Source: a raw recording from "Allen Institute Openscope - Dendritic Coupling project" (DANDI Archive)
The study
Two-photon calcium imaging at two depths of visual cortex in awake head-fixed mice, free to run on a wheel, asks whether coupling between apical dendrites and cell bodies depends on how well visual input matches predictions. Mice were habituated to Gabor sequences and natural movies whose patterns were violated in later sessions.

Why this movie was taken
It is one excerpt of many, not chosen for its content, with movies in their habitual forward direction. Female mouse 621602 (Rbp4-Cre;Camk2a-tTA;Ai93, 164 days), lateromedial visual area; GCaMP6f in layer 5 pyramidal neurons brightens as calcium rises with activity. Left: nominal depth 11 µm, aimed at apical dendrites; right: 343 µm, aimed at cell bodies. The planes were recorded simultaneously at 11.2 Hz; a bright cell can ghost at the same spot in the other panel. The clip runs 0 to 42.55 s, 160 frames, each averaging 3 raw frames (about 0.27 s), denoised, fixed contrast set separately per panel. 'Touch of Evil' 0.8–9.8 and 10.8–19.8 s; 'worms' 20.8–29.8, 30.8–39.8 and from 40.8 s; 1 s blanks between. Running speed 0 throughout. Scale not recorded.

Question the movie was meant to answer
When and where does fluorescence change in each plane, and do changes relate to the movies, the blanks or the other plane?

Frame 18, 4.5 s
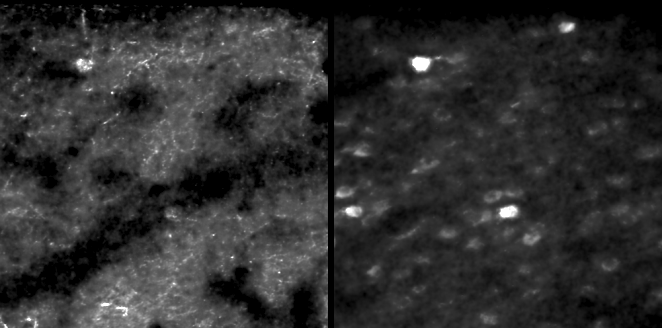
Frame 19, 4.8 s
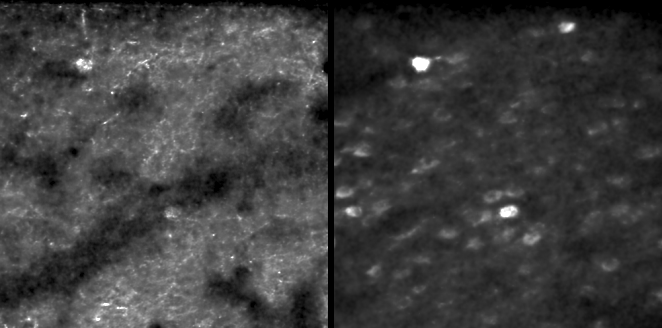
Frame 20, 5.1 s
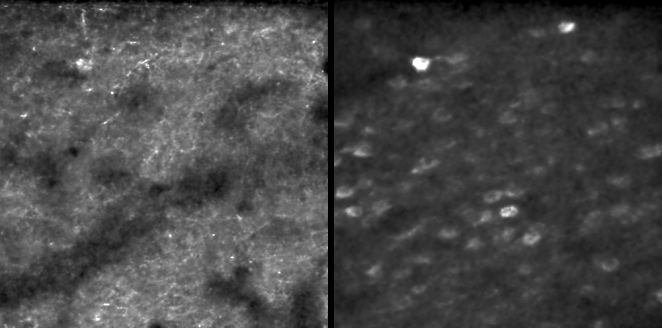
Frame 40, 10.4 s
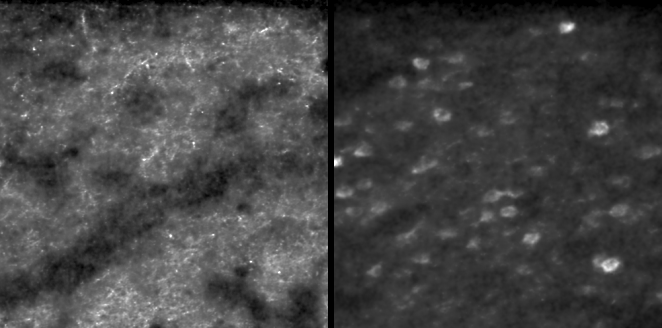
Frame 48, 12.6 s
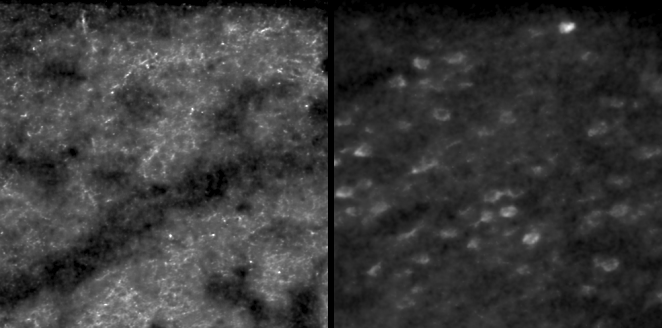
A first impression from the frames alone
One set of tuft branches lights only with the larger bursts of one soma and stays dark in its smaller burst. Seen: the lower-left branches brighten at about 4.5, 11.5 and 31.8 s, each time with this soma, while the other active cells differ between events. At 19.8 s the soma gives a smaller burst and the branches stay dark. Established: small somatic events often fail to reach layer 5 tufts. Inference: this is a candidate soma-tuft pair with a size threshold for invasion, which is the quantity the experiment wants. The branches are not over the soma, so a ghost is unlikely. Shared input to a different parent remains possible, and this pair was picked out after watching many structures.

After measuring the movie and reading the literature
Dendrite spot follows one neuron's bigger bursts
In one 43-second clip, a short piece of dendrite near the brain surface lit up with all three large bursts of one deep nerve cell but not detectably with its single smaller burst, which fits the known loss of weak activity on the way to distant dendrites, although the clip cannot show that the piece belongs to that cell.

The test that would settle this claim, tracing the branches to the soma, cannot be run, and there is one small burst, so a threshold cannot be established.

Layer 5 pyramidal cells send an apical dendrite to the surface, and weak somatic firing often fails to raise calcium there. The first reader proposed one such pair.

The soma is real and fires four times in 160 frames. Pixels the display never clips put the 19.8 s burst at 0.27-0.46 of the three larger ones, with the same footprint.

The branches are only partly as described. Of six lower-left segments, D and A rise clearly in 3 of 3 large bursts (A weakly in the second), E strongly in two, C in two, B and F in one. B follows another cell that fired once; C is late in one event. So there is no single fixed set. The coincidence itself is not chance: three areas pass all three bursts, while 0 of 2,000 triples of other real somatic events gave even two. D matches this soma at r = 0.85, the next of 172 regions at 0.45.

At the smaller burst D stays within noise. Linearly scaled copies of D inserted elsewhere were always detected; squared copies in 70-100% and cubed copies in 14-70%. D is therefore less than proportional, in 1 of 1 small burst, but a steep smooth relation survives. Against the reading, A scales linearly when judged from the second burst, and E nearly skips the third.

Could processing have made this? Shrinking, three-frame averaging and excerpting would not remove a D response alone, but the authors' denoising might suppress a weak brief transient, and injection after denoising cannot test that. Clipping flattens the large heights. The excerpt limits the count. A focus shift is unlikely, though fine sensitivity is untested; ghosting is excluded by position.

The best account is that D, probably with A, belongs to this soma and that its smaller burst was attenuated on the way. Identity, propagation and mechanism are inferred. An unimaged parent and a detection or indicator effect remain.

The pair is untestable in two other sessions of this mouse, and 0 of 4 movies gave a clean repeat.

I found no paper on this dataset. Francioni and colleagues already showed in V1 that smaller somatic events are preferentially lost towards the tuft, about 40% overall. What is left is an unproven example in area LM and a weak hint that different bursts recruit different branches.

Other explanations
1. Unimaged parent or shared input, silent at 19.8 s. Against: no imaged cell fits D better. For: cells outside the plane are unseen, and B follows another cell (349,210), r = 0.87, that fired once, in event 1. About 0.2.

2. Indicator or detection floor without biology: a steep calcium-to-fluorescence relation, or the authors' denoiser removing a weak brief transient. Against: linear copies of D would be seen in the displayed data, and 25-49 unit rises are visible in E and A. For: injection could only be done after denoising, and squared scaling nearly fits. About 0.2-0.25.

3. Focus shift hiding the branch at 19.8 s. Against: lower-left pattern correlation with the rest of the clip is 0.834 at the small burst, 0.846 in event 2, 0.833 in event 3; lateral shift at most 0.1 px; another day's plane gives 0.24. For: event 1 is lowest at 0.767, and 1-2 µm sensitivity is untested. About 0.05-0.1.

4. Crosstalk ghost. Against: branches are not over the soma, and the deep plane at D, A and E does not track them. The true ghost, over the soma, is clear in event 1 (74) but not in event 2 (3.5) or 3 (18, noise sd 12), so ghosts are not proportional after processing. About 0.02.

5. Chance or selection. Against: 0 of 2,000 real-event triples. It remains one hand-picked pair; of 10 testable somata in this clip only this one gave low-null areas.

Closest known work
Nearest: PMC6974354 (Francioni et al., eLife 2019), passages opened. Same: awake mouse visual cortex, layer 5; smaller proximal transients are more often undetected distally; about 40% of somatic events attenuate before the tuft; almost all tuft events appear in the soma. Its Video 2 caption describes trunk signals absent from the tuft. Differs: known same-cell compartments, mostly GCaMP6s, planes 170 µm apart (soma-to-tuft loss extrapolated), V1 not LM; branch-specific tuft events 3.8% and small. Left as new here: only an unproven example in LM at a larger plane separation, and the weak hint of changing branch subsets.

PMC10860604 (Gillon et al., J Neurosci 2024), passages opened: related question, not the same neurons.
PMC10192216 (Sci Data 2023), passages opened: dataset paper, no soma-tuft pairs.
PMC13537764 (eLife 2026), passages opened: frontal cortex tuft and soma encoding, mentions independent hemi-trees; no event-size test in the passages read.
PMC8979587 (eLife 2022), not opened beyond the abstract's start: back-propagating spikes fail to evoke calcium in some branches of layer 2/3 cells.

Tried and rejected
- One fixed branch set: rejected; masks from the three events share 14-50 pixels and segments differ in their events.
- Ghosting as source of the branches: rejected.
- Neighbour contamination of the small burst: rejected, same centroid.
- Clipping as the cause of the missing response: rejected; no D or E pixels and at most 2 A pixels clip in frames 74-76, and unclipped pixels agree. Clipping does invalidate comparing large heights, and my first linear prediction (36-44) used clipped soma values; the rim correction lowers the expectation.
- Random frames as the only null: replaced with real somatic event times; result unchanged.
- Visual locking: bursts fall 3.7, 0.7 and 1.0 s into three movies and the small one at a movie's offset (arithmetic from the record).
- Neighbouring-window similarity as a focus test: inflated by slow correlations, replaced by distant windows.
- Generic search in five movies for other size-dependent pairs: most hits lay near the shifted null or were stimulus-locked.

